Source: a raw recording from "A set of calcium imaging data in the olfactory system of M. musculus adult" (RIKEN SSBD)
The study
In vivo two-photon GCaMP imaging of the adult mouse olfactory system, from sensory neurons to mitral/tufted cells, comparing activity during nasal airflow (natural breathing, artificial sniffing or continuous flow) and during odors at several dilutions.

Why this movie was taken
It is one trial of a series pairing odors (guaiacol, acetophenone) with periodic or continuous airflow; it was not chosen for what it shows and may be uneventful. Olfactory bulb of a living mouse, mitral/tufted cells (dendrites in glomeruli, inferred); GCaMP variant not recorded. Guaiacol 1:1000 and periodic airflow, one artificial sniff per 0.6 s, are inferred from file labels (the airflow also from the series' signals). Stimulus times are not recorded; odor onset at about 54 s is inferred from sampled trials of the series. Both panels show the same 509 x 24 µm strip, 0.66 µm per pixel. Top: fluorescence (gray). Bottom: dF/F against the 47-52 s mean, blurred: black no change, red to yellow to white increase, blue to cyan decrease. 207 frames, 0.106 s apart, each the mean of 3 scans, cover 47.0-68.8 s of a 76 s recording. No motion or bleaching correction; detector offset not subtracted.

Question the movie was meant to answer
Does fluorescence in this strip change with the sniff cycle or around the inferred odor time, and if so where, when and in which direction?

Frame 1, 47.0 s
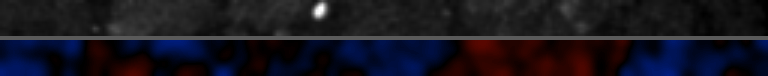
Mitral and tufted cells, the output neurons of the olfactory bulb, send apical dendrites into glomeruli, where they receive glutamate from sensory axons that generally share one odorant receptor type. Periglomerular and short-axon cells shape that input, so dendritic calcium, reported here by GCaMP, can rise with excitation or fall when inhibition suppresses ongoing firing. Sensory neurons are known to respond to airflow itself as well as to odor, so each artificial sniff, one every 0.6 s, could impose a rhythm on the glomeruli before any odor arrives. The trial asks how guaiacol, expected near 54 s, adds to or disrupts that rhythm.

The tissue is now in its pre-odor state. Dim, broad patches of neuropil, probably dendritic tufts of several glomeruli, cross the strip, along with one compact, very bright body about 10 µm across, possibly a cell body with strong GCaMP expression or high resting calcium. A stretch of neuropil roughly 100 µm long sits slightly above its 47-52 s mean while much of its surroundings sits slightly below. This could be glomeruli caught at different points of the sniff cycle, but noise or slight brain movement could do the same, and one frame cannot show a rhythm.

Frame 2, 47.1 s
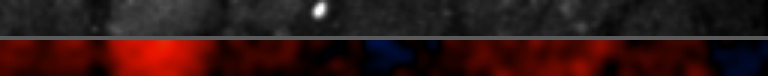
The tuft dendrites of one glomerulus probably took up calcium together within about 0.1 s, well before the inferred odor time. A stretch of neuropil about 65-70 µm long, the size of a typical mouse glomerulus, went from near or slightly below its mean to clearly above it, and it also brightened in the raw fluorescence. Its fairly sharp borders fit cells sharing one glomerulus's sensory input: a synchronous burst of glutamate from its axons would depolarize the tufts and open their calcium channels.

An artificial sniff reaching airflow-sensitive sensory neurons is a likely trigger, but spontaneous bursting would look the same until the rise repeats every 0.6 s. Much of the remaining strip rose only weakly, and the stretch already raised at 47.0 s stayed mildly so. The compact bright body held its position and brightness, which argues against a large sideways shift of the brain, though not against a small change in focus.

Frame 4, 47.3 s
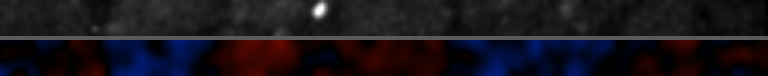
The tufts of the strongly active glomerulus lost their calcium signal within about 0.2 s, falling through an intermediate level to slightly below their mean, and the raw fluorescence dimmed too. The simplest reading is that the glutamate burst ended and the dendrites cleared or buffered their calcium, perhaps helped by periglomerular inhibition. The dip need not mean suppression, because the 47-52 s mean probably includes activity peaks, so a resting trough would sit below it.

The strip did not fall together. A longer stretch farther along also went from mildly raised to below its mean, while the adjoining neuropil and the patch just beyond the bright body stayed or became slightly raised. Glomeruli may therefore follow the airflow with different delays, as known from other recordings, but these weak differences could be noise. A fall this quick could also include a focus shift with heartbeat or breathing, though the bright body looks steady. One rise and fall fits a 0.6 s sniff cycle without establishing it.

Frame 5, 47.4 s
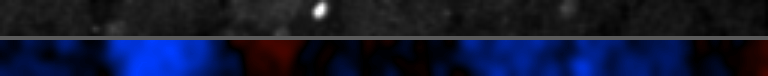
The tufts of the strongly active glomerulus kept losing calcium signal and are now well below their 47-52 s mean, with dimmer raw fluorescence. The decline has spread: the longer stretch farther along fell further and widened into neuropil that was mildly raised, while the patch beyond the bright body dropped to about its mean. Only the neuropil beside the first glomerulus stays slightly raised, over a shrinking area, along with a small spot at the strip's far end. Glutamate input has probably paused across several glomeruli, letting pumps and buffers clear dendritic calcium, as expected between sniffs.

The staggered fall makes different glomerular delays somewhat more plausible, with the lagging neuropil perhaps receiving later input. The depth of the first glomerulus's trough fits the large swing it showed on the way up, but cannot separate withdrawn excitation from active periglomerular inhibition. The bright body looks unchanged, so a whole-field dimming is unlikely, though a slight focus change remains possible. A renewed rise near 47.7 s would support sniff locking.

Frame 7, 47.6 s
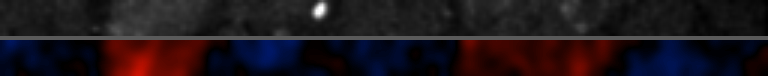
The tufts of the first glomerulus took up calcium again about half a second after their earlier rise, which fits the 0.6 s sniff cycle within the 0.1 s sampling. Their signal sank slightly further until 47.5 s, then jumped above its mean within one frame as the raw fluorescence brightened over the same 65-70 µm. A fresh burst of glutamate from sensory axons, probably driven by airflow, would explain so abrupt a recruitment.

The longer stretch farther along, mildly raised at 47.0 s, has risen again too, but its trough was already shallowing by 47.5 s, so it may lead slightly. The neuropil beside the first glomerulus went the other way, from mildly raised through about its mean to below it. It may receive later airflow input or be inhibited by neighbouring glomeruli. Opposite changes beside a steady bright body argue against whole-field dimming or brightening. Two rises make sniff locking more likely; further cycles must confirm it.

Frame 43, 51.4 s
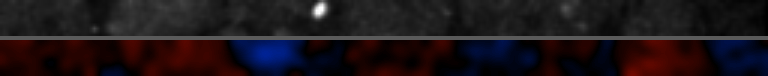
The glomeruli are still following the airflow rhythm, with no lasting shift in their calcium before the inferred odor time. In the latest cycle, the first glomerulus's tufts jumped from their deepest trough to above their mean between 51.1 and 51.2 s, six 0.6 s periods after the 47.6 s rise, and every cycle between repeated a swing of about 50 percentage points of dF/F. Sniff locking is therefore the likeliest explanation; in trials of the same series with continuous airflow, this glomerulus shows no such rhythm before odor, which also argues against heartbeat or breathing movement. Its calcium peaked near 51.3 s and is now falling: the abrupt rise fits synchronized sensory input, and the slower decline fits calcium clearance and GCaMP's decay.

Several regions keep their own phase. The longer stretch farther along again bottomed about 0.1 s earlier, and over many cycles its rise leads by about 0.05 s, while the patch beyond the bright body rises later and is still climbing. Different receptor inputs or local inhibition could set these delays. The neuropil beside the first glomerulus is different. Its signal lags the sniff only loosely and varies from cycle to cycle, and in this cycle it has stayed low instead of rising. Its opposition at 47.6 s is therefore better read as irregular local activity with a weak sniff component than as a fixed delay.

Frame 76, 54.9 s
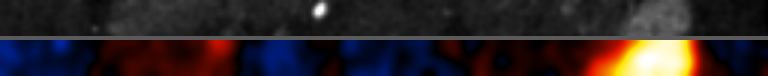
Guaiacol has probably reached the sensory neurons feeding one glomerulus near the far end of the strip, and its tufts are now filled with calcium. Until 54.5 s this patch showed only weak, sniff-sized swings. It rose moderately at 54.6 s, soared by 54.7 s, peaked near 54.8 s and is only slightly lower now, far above any earlier change. Raw fluorescence brightened over a sharply bounded area about 45-50 µm wide while the bright body stayed steady, as expected if convergent axons of one receptor type released much more glutamate than during odor-free sniffs. A repeat trial with the same labels shows the same burst near this time, so a spontaneous burst is unlikely.

The first glomerulus was disturbed too. Its tufts jumped between 54.6 and 54.7 s, about 0.1 s ahead of their pre-odor rhythm and from a trough about half as deep as usual, though only to the usual peak. Guaiacol may be exciting its sensory neurons early, or odor switching may have disturbed the airflow; one cycle cannot tell. The longer stretch in between, which used to lead it, was still below its mean at 54.7 s and is now only weakly raised, and the neuropil at the strip's opposite end stayed below its mean instead of rising. The lost rises are thus not confined to the activated glomerulus's neighbour. Widespread inhibition, or odor weakening the airflow-driven input itself, could explain them.

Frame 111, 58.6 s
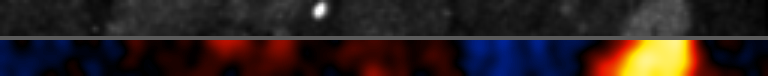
Guaiacol now drives two glomeruli, each once per sniff. In the far one the pulses ride on sustained excitation: over the latest cycle its tuft calcium fell to a trough at 58.2 s that was still clearly above the pre-odor mean, then climbed to a peak at 58.4 s about as high as the first response; it is now declining again. Sensory axons probably release a fresh glutamate burst with each sniff before the tufts clear the previous calcium load, and slow GCaMP decay could add to the raised trough.

The first glomerulus responds as well. From 55.5 s its peaks nearly doubled, from about 24% above the pre-odor mean to 41-51%, while its troughs still fell below that mean, so odor strengthens its sniff-locked burst with little sustained component. Its rise also moved about 0.07 s earlier in the sniff, as at 58.2-58.3 s. Odor binding probably adds to its airflow-driven input and brings its sensory neurons to threshold sooner. Trials with continuous airflow support this, because guaiacol strongly excites the same glomerulus there.

Other glomerular regions lost activity. The stretch beside the far glomerulus stayed below its mean throughout the cycle, its swing roughly halved and slightly delayed, and the neuropil at the opposite end of the strip did the same without the delay. The patch beyond the bright body dipped near 55.3 s, then regained its later rise. Lateral inhibition through periglomerular or short-axon cells could cause this, but so could odor reducing the airflow-driven sensory input; in other work, suppressed mitral/tufted calcium was nearly always matched by reduced glutamate [PMC8059884].

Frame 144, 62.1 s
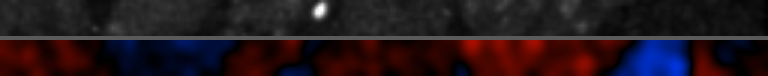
Odor excitation has ended in both responsive glomeruli, and each now shows weaker airflow responses than before guaiacol. The far glomerulus gave its last strong pulse near 60.2-60.3 s, failed to rise with the next sniff, crossed its pre-odor mean at about 61.0 s and has stayed below it, with little of its former sniff-paced swing. The odor has probably ended, though offset is not recorded. Lingering inhibition, post-excitatory hyperpolarization of the output neurons, or depressed release from adapted sensory axons could each hold calcium down; bleaching confined to this glomerulus is less likely.

The first glomerulus lost its enlarged bursts at the same sniff and returned to its pre-odor timing. Its peaks then shrank from about 35% above the mean at 60.2 s to 16% at 60.9 s, and they now fall slightly short of it, while its troughs hardly changed. The loss is therefore mainly of the airflow-driven burst, and its start at odor offset links it to the preceding response rather than to slow drift. Adaptation of sensory neurons that detect both airflow and guaiacol is a plausible cause.

The stretch beside the far glomerulus, and the neuropil at the opposite end, rose above their means again with the first sniff after the last pulse, at 60.9 s; in the latest cycle the stretch bottomed near 61.8 s and rose clearly by 62.0 s. So prompt a recovery fits release from lateral inhibition, but odor directly reducing their sensory input would look the same.

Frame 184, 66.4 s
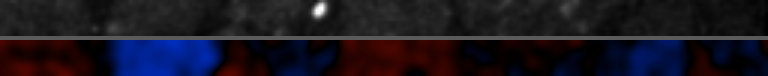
The first glomerulus still follows the airflow, but most of its sniff-driven burst has gone. Its tufts reached a trough at 66.0 s and jumped up between 66.0 and 66.3 s, yet the swing is now only about 16-18 percentage points of dF/F, against about 50 before odor. Its peaks slid from just under the pre-odor mean at 62.1 s to about 16% below it by 65.1 s and have since levelled off, while its troughs deepened only slightly. A shrinking peak over a nearly fixed trough points to weaker airflow drive, through adapted sensory neurons, depressed axon release or inhibition of the burst, more than to a downward shift of the whole signal. Bleaching or a focus change is unlikely: neighbours still rise above their means, and in continuous-airflow trials the same glomerulus did not fall below its baseline after guaiacol.

The guaiacol-driven glomerulus at the far end remains below its mean throughout the cycle, somewhat less deeply than at 62.1 s, with a small but growing swing and a trough near 66.0 s. Its suppression is probably easing slowly. It sinks below baseline after odor even under continuous airflow, so it probably loses tonic activity as well as sniff-driven bursts. The stretch beside it again recovers just before the first glomerulus, and the patch beyond the bright body rises later, so the pre-odor order of these regions holds after the odor response.

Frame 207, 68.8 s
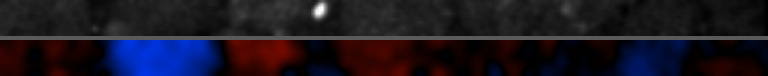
The guaiacol-driven glomerulus at the far end is regaining its airflow rhythm: over the latest sniff its tuft calcium sank to a trough near 68.5 s and climbed back to about the pre-odor mean by 68.7 s, a larger swing than at 62.1 or 66.4 s. It has already slipped slightly below the mean again. Sensory drive is probably getting through as post-odor inhibition, output-neuron hyperpolarization or depression of axon release wears off. A recovering swing also makes bleaching an unlikely cause of its earlier silence.

The first glomerulus still follows each sniff, rising from its trough between 68.5 and 68.7 s, but stays below its mean throughout. Its peaks and troughs match those at 66.4 s, so its loss has stabilized without recovering. Both glomeruli that guaiacol excited have thus kept weakened airflow responses, which suggests a shared aftereffect such as sensory adaptation, recovering at different rates; separate inhibition of the first one remains possible.

Neighbours keep their order, the intervening stretch rising above its mean by 68.6 s and the patch beyond the bright body by 68.8 s. The regions that guaiacol had only suppressed have full-sized sniff responses again, so the airflow itself has not weakened.

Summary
Sensory axons sharing a receptor type converge on one glomerulus and excite the tuft dendrites of mitral and tufted cells there; local interneurons shape the output. Before odor, airflow probably drove this circuit. The first glomerulus's tufts took up calcium abruptly every 0.6 s (47.1, 47.6, 51.2 s), while neighbouring regions rose earlier or later. Continuous-airflow trials of the series lack this rhythm.

From 54.6 s, probably as guaiacol arrived, one glomerulus about 45-50 µm wide near the strip's far end gained far more calcium, giving ten sniff-spaced pulses of similar height on a raised floor. The last peaked at 60.2 s, probably just before odor offset. The first glomerulus responded too: from 55.5 s its peaks nearly doubled and came about 0.07 s earlier in the sniff. The stretch beside the far glomerulus and the neuropil at the opposite end lost about half their swing and stayed below their means, then recovered at 60.9 s. Afterwards the far glomerulus fell below its pre-odor mean and partly recovered by 68.8 s. The first glomerulus's swing shrank to about a third of its pre-odor size and did not recover.

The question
Yes. The movie answers clearly that, where and when fluorescence changes, and only partly why. Sniff-period swings in both directions occur in several regions, steepest in the first glomerulus (47.4-47.6, 51.1-51.4 s). Around the inferred odor time, the far glomerulus rises strongly (54.6-54.9 s), pulses until 60.2 s, then crosses below baseline near 61.0 s. The first glomerulus's bursts grow (55.5-60.2 s), then dwindle (60.9-65 s). The intervening stretch and the opposite end are reduced only during the odor. A repeat trial shows the same pattern, and the steady bright body argues against large movement. Stimulus times are not recorded and there is no blank trial, so attributing these changes to airflow and guaiacol remains inference, well supported by the series.

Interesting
1. The far glomerulus adapted little over ten sniffs, yet stayed suppressed for nearly eight seconds afterwards; the first glomerulus lost most of its airflow response just after its own, weaker odor response. Adapted sensory neurons, depressed axon release or lasting inhibition could explain both. In continuous-airflow trials only the far glomerulus falls below baseline after guaiacol, so the first one probably loses sniff-driven bursts and the far one tonic activity as well. I am confident of the pattern, not the mechanism. Imaging axon calcium or glutamate release alongside the tufts, with and without GABA-receptor block, would separate these.

2. The intervening stretch and the opposite end lost their rises during odor and regained them within one sniff. Lateral inhibition is possible, but in other work suppressed mitral/tufted calcium nearly always came with reduced glutamate [PMC8059884], and under continuous airflow guaiacol slightly raised the stretch's signal. Odor weakening the airflow-driven input is therefore a serious alternative. Confidence is high for the effect, low for the cause. Optogenetically activating only the far glomerulus's axons would test it.

3. Guaiacol rearranged sniff timing. The stretch normally rises about 0.05 s before the first glomerulus; during odor it rose about 0.05 s after it, because the first glomerulus advanced and the stretch was slightly delayed. The old order returned at odor offset, even though the first glomerulus's swing stayed small, so timing follows the presence of odor and not the size of the response. The repeat trial agrees. Varied sniff periods and concentrations would show whether the shift is fixed in time or in phase.

